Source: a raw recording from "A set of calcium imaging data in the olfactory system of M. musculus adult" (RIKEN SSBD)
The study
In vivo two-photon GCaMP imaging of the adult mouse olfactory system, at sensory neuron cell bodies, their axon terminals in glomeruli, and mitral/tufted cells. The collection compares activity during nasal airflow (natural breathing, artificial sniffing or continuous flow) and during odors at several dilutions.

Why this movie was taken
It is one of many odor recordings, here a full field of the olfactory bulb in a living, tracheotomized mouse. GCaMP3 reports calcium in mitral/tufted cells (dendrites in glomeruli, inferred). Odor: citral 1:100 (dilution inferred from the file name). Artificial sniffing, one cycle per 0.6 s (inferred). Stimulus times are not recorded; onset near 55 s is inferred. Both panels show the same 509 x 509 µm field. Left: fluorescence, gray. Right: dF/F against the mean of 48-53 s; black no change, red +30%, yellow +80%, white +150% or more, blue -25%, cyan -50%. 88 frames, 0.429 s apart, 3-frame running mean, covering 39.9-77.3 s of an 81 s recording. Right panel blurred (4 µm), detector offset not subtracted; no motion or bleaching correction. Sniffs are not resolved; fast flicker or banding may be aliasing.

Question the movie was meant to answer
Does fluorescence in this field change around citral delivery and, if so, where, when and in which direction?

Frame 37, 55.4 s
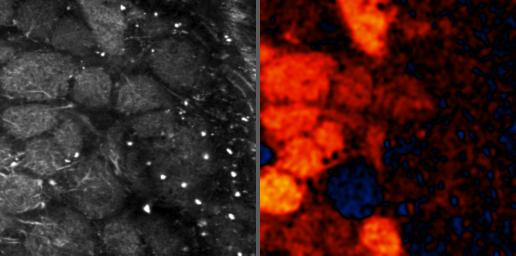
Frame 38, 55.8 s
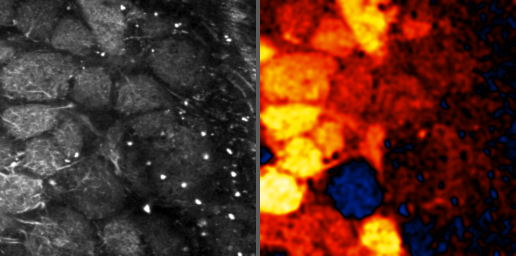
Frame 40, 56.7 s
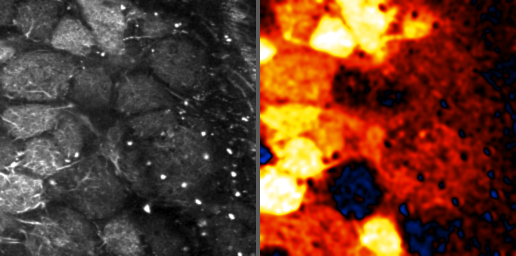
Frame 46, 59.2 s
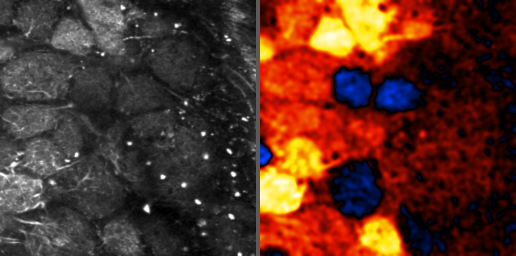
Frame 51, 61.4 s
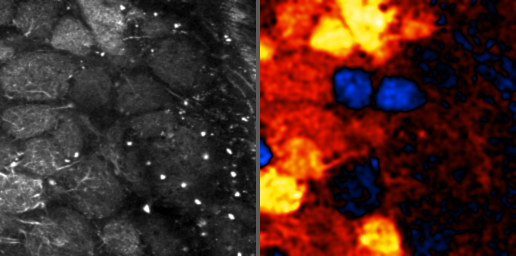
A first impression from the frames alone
Brief excitation flips to deep suppression that does not recover for about 10 s after the inferred offset. Frames: both glomeruli gain weakly at 55.4-55.8 s, are near baseline at 56.7 s, and are uniformly below reference by 58.0 s. They stay there to 77.3 s, while most excitation collapses at 67.4-68.3 s and the field-edge suppression recovers. Knowledge: suppressed mitral/tufted calcium can follow loss of axonal glutamate or interneuron inhibition. Inference: suppression is uncoupled from surrounding excitation, so it is not simply lateral inhibition from active neighbors. A long-lived change in axon input, long-lasting inhibition or lingering odor at these receptors would fit. According to the earlier notes, one member was strongly excited in another trial of this field, which would make its sign state-dependent.

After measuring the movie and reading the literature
Odor briefly excites, then silences, two bulb glomeruli
In a mouse smelling citral, two neighbouring relay stations of the olfactory bulb rise for about a second, then fall below their starting level, lose their sniff-linked flicker, and stay that way for about ten seconds after the odor seems to end, for a reason these recordings cannot show.

No axon imaging, blank trial, drug or breathing trace is available, so the cause of this event is untested. The event itself is clear. Two neighbouring glomeruli brighten for about 1.3 s, by 37% and 28%, cross their starting level near 56.8 s, and settle 18-26% below it until the file ends at 77.3 s. Most neighbouring excitation collapses at 67.4-68.3 s, the inferred odor end, so the low state outlasts it by about 10 s. Of 19 regions measured, three are at least 15% down late in the odor and only these two at the end.

The left member repeats in 3 of 3 citral trials. The right repeats in 2 of 3; in trial 7 it rises 198% and ends about 10% below baseline. All movies show one field, one odor and one animal.

Processing is unlikely to have produced it. The drop is in the gray panel in absolute units; motion is under 0.3 pixel, and the pre-odor trend is slightly upward. The 3-frame mean blurs timing by about 0.4 s and weakens sniff ripple, but does so in every glomerulus. The excerpt hides what follows. Stray light may supply part of the early rise, and perhaps all of it for the right member in trial 9.

The pair also loses sniff-linked activity. A 0.6 s sniff sampled at this rate should appear as a 0.66 Hz ripple. In 8 of 8 glomerulus-trials with at least 15% suppression late in the odor, most of that ripple is gone. The field-edge glomerulus is the best control: it loses ripple when suppressed and regains both ripple and baseline afterwards in 3 of 3 trials. Two measurements limit this. Two excited glomeruli, BL and M2, also lose ripple afterwards with little baseline drop, and the ripple is an alias without a breathing trace.

Loss of ongoing respiratory drive is therefore the best description; where it is lost is inferred. Receptor-neuron adaptation or inhibition fits the reported pairing of mitral/tufted suppression with reduced glutamate. Lasting bulb inhibition remains a serious rival. Two strongly active neighbours persist to the end, so independence from surrounding excitation is not shown.

The nearest opened paper, PMC8474650, already reports mitral/tufted glomeruli that switch from excitation to suppression on repetition. What may be new is the lasting within-trial flip with joint loss of baseline and sniff ripple. That tonic state sets response sign rests on one glomerulus in three trials, and another, Big, speaks against it. The likely source paper (reference) could not be read.

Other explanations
1. Long-lasting inhibition in the bulb (periglomerular, GABA-B, presynaptic, interglomerular): 0.35, overlapping with the main reading as to site. For: PMC11908152 models falling responses of high-affinity glomeruli through interglomerular inhibition; PMC8474650. Against simple lateral inhibition from currently active cells: the drop persists after most excitation collapses. But L2 and Tri are still +72 and +87% at the end, so 'uncoupled from surrounding excitation' is not established.

2. Lingering citral holding a sensitive receptor silent: a variant of the peripheral account, not separable. L2 and Tri stay high, which fits lingering odor or after-activity.

3. Focus, motion, bleaching, absorption: 0.03. Against: measured shift, pre-odor slope, quiet-glomerulus texture, glomerulus-shaped borders, repeats. Texture loss inside the pair alone cannot tell focus from activity.

4. Display or dF/F: 0.01. The drop is in the gray panel in absolute units.

5. After-hyperpolarisation set by preceding excitation: 0.05. Against: P1/P2 in trials 8-9 are weakly excited and fall most; BL after +220% ends at -5 to -12%.

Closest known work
Nearest: PMC8474650 (opened by passages): two-photon M/T glomeruli; 18/500 excited by the first odor pulse and suppressed by later ones, 9/500 suppressed, 2/500 off-increase then suppression. Same: polarity change, as P2 from trial 7 to 8-9. Left as new relative to the passages read: lasting within-trial flip, with joint loss of baseline and sniff ripple, in one field.

PMC8059884 (opened by passages): glutamate onto M/T; suppressive 7.2%, biphasic 3.5% of glomerulus-odor pairs; M/T suppression with reduced glutamate. Differs: 2-4 s odors, no 10 s persistence in the passages read.

PMC11908152 (opened by passages): sensitive M/T glomeruli respond less at high concentration. Differs: concentration, not time.

PMC4585128 (opened by passages): minutes-long habituation, mainly peripheral. Differs: evoked response, not baseline.

PMC7335155 (opened by passages): receptor antagonism; inhibitory responses in receptor-neuron glomeruli. Differs: input.

PMC7378796 (opened by passages): odor-free sniff locking of bulb output. Differs: loss of locking by odor not seen in the passages read.

PMC4672005 (opened by passages): adaptation in M/T spikes; no matching lasting suppression seen in the passages read.

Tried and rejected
Motion, duplicates, pre-odor drift: rejected. Field-wide focus or absorption: rejected. Early rise as pure haze: rejected for trial 8, open for P2 in trial 9. Ripple loss as mere dimming: rejected, it falls from 1.5-2.0% to 0.1-0.5% of the mean. My earlier claim that only suppressed glomeruli lose ripple: wrong, withdrawn (BL, M2). 'More ripple means more suppression': rejected, Sup has 1.6 units, dips only mildly and keeps its ripple. 'Fixed floor' as a rule: narrowed; P2 tests it, P1 barely does since its start varied only 47-51. One search was refused.

